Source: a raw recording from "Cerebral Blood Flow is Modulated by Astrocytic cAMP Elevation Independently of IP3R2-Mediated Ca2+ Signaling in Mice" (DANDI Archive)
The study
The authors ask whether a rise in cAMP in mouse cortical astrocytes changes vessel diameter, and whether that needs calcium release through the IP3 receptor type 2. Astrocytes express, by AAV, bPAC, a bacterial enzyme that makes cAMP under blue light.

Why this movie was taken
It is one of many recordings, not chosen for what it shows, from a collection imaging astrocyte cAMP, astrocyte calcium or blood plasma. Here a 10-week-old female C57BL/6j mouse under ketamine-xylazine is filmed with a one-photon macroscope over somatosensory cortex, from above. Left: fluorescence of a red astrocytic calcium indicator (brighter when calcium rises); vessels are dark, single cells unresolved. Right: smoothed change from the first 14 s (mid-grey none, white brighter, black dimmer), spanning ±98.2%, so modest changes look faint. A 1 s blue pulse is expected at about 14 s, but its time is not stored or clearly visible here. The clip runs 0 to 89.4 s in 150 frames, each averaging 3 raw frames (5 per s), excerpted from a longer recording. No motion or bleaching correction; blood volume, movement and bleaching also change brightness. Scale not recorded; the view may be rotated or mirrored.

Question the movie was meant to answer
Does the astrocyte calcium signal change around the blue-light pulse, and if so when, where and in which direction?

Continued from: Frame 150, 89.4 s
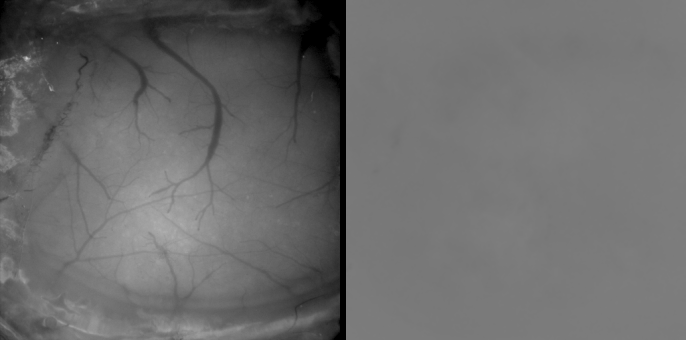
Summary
Astrocytes wrap cortical vessels with endfeet and store calcium in the endoplasmic reticulum, releasing it largely through IP3R2. Here bPAC should make cAMP in them under blue light, and the red indicator reports whether calcium follows. The astrocytes showed no shared activity until 13.8 s, only a 1-2% sag. At 14.4 s the signal stepped up 7-10% nearly everywhere, rim included; this matches the camera's leak of blue light in other recordings of the same mouse. From 15.0 s a tissue-patterned rise followed, reaching 40-75% by 15.6 s and peaking near 16.8 s, with the cortex around the smaller vein's tips strongest throughout and at or beyond the top of the scale. The near-simultaneous onset and fixed borders suggest that many cells were triggered together, with no travelling wave. The signal then fell by about a fifth every 1.2 s until about 23 s, probably as SERCA and plasma-membrane pumps outpaced release. A slow, nearly straight tail crossed baseline at about 76-79 s and ended 3-6% below it. Resolvable vessels showed no clear calibre change, but small arterioles are too fine to judge.

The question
Yes: the astrocyte calcium signal rises around the expected pulse. It is nearly flat at 11.4 s and 13.8 s, steps up with the light at 14.4 s, takes on a tissue pattern at 15.0-15.6 s, peaks near 16.8 s and is falling by 18.6 s. The rise covers the exposed cortex, strongest around the smaller vein's tips and weaker over large veins and at the rim; 16.2 s and 21.6 s show this best. Direction and approximate timing are clear, but the top of the change scale hides the exact peak in the most responsive tissue. The answer is partial overall: pulse time is not recorded in this file, some indicator brightening by light is possible, and the late decline is partly drift. bPAC dependence and IP3R2 involvement are untested.

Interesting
1. Astrocytes around the smaller vein's tips respond most and keep the same border as they fade. Uneven bPAC expression or light dose is the likeliest reason (moderate confidence); a regional difference in astrocytes is possible. Mapping expression by histology and moving the light spot would separate these.

2. The signal falls quickly, then slowly, while small mottled patches in the lower centre and to one side briefly lag, raising their lead over their surroundings by a few percent until about 22-24 s. Calcium release may adapt while cAMP persists, leaving a weak tail. Confidence is moderate for the two phases but low for a calcium cause of the tail, since it slides almost straight through baseline, the margin drifts too and a sag preceded the pulse. A cAMP sensor in the same cells, a bPAC-free control, IP3R2 knockouts and two-photon imaging of the patches would test this.

3. By 89.4 s a diffuse dip of about 8-10% lies beside the smaller vein's trunk, growing after about 66 s in tissue that responded strongly. It could be a calcium undershoot or delayed blood-volume rise (low confidence; bleaching contributes). Simultaneous plasma imaging and a calcium-insensitive red reporter would distinguish them.

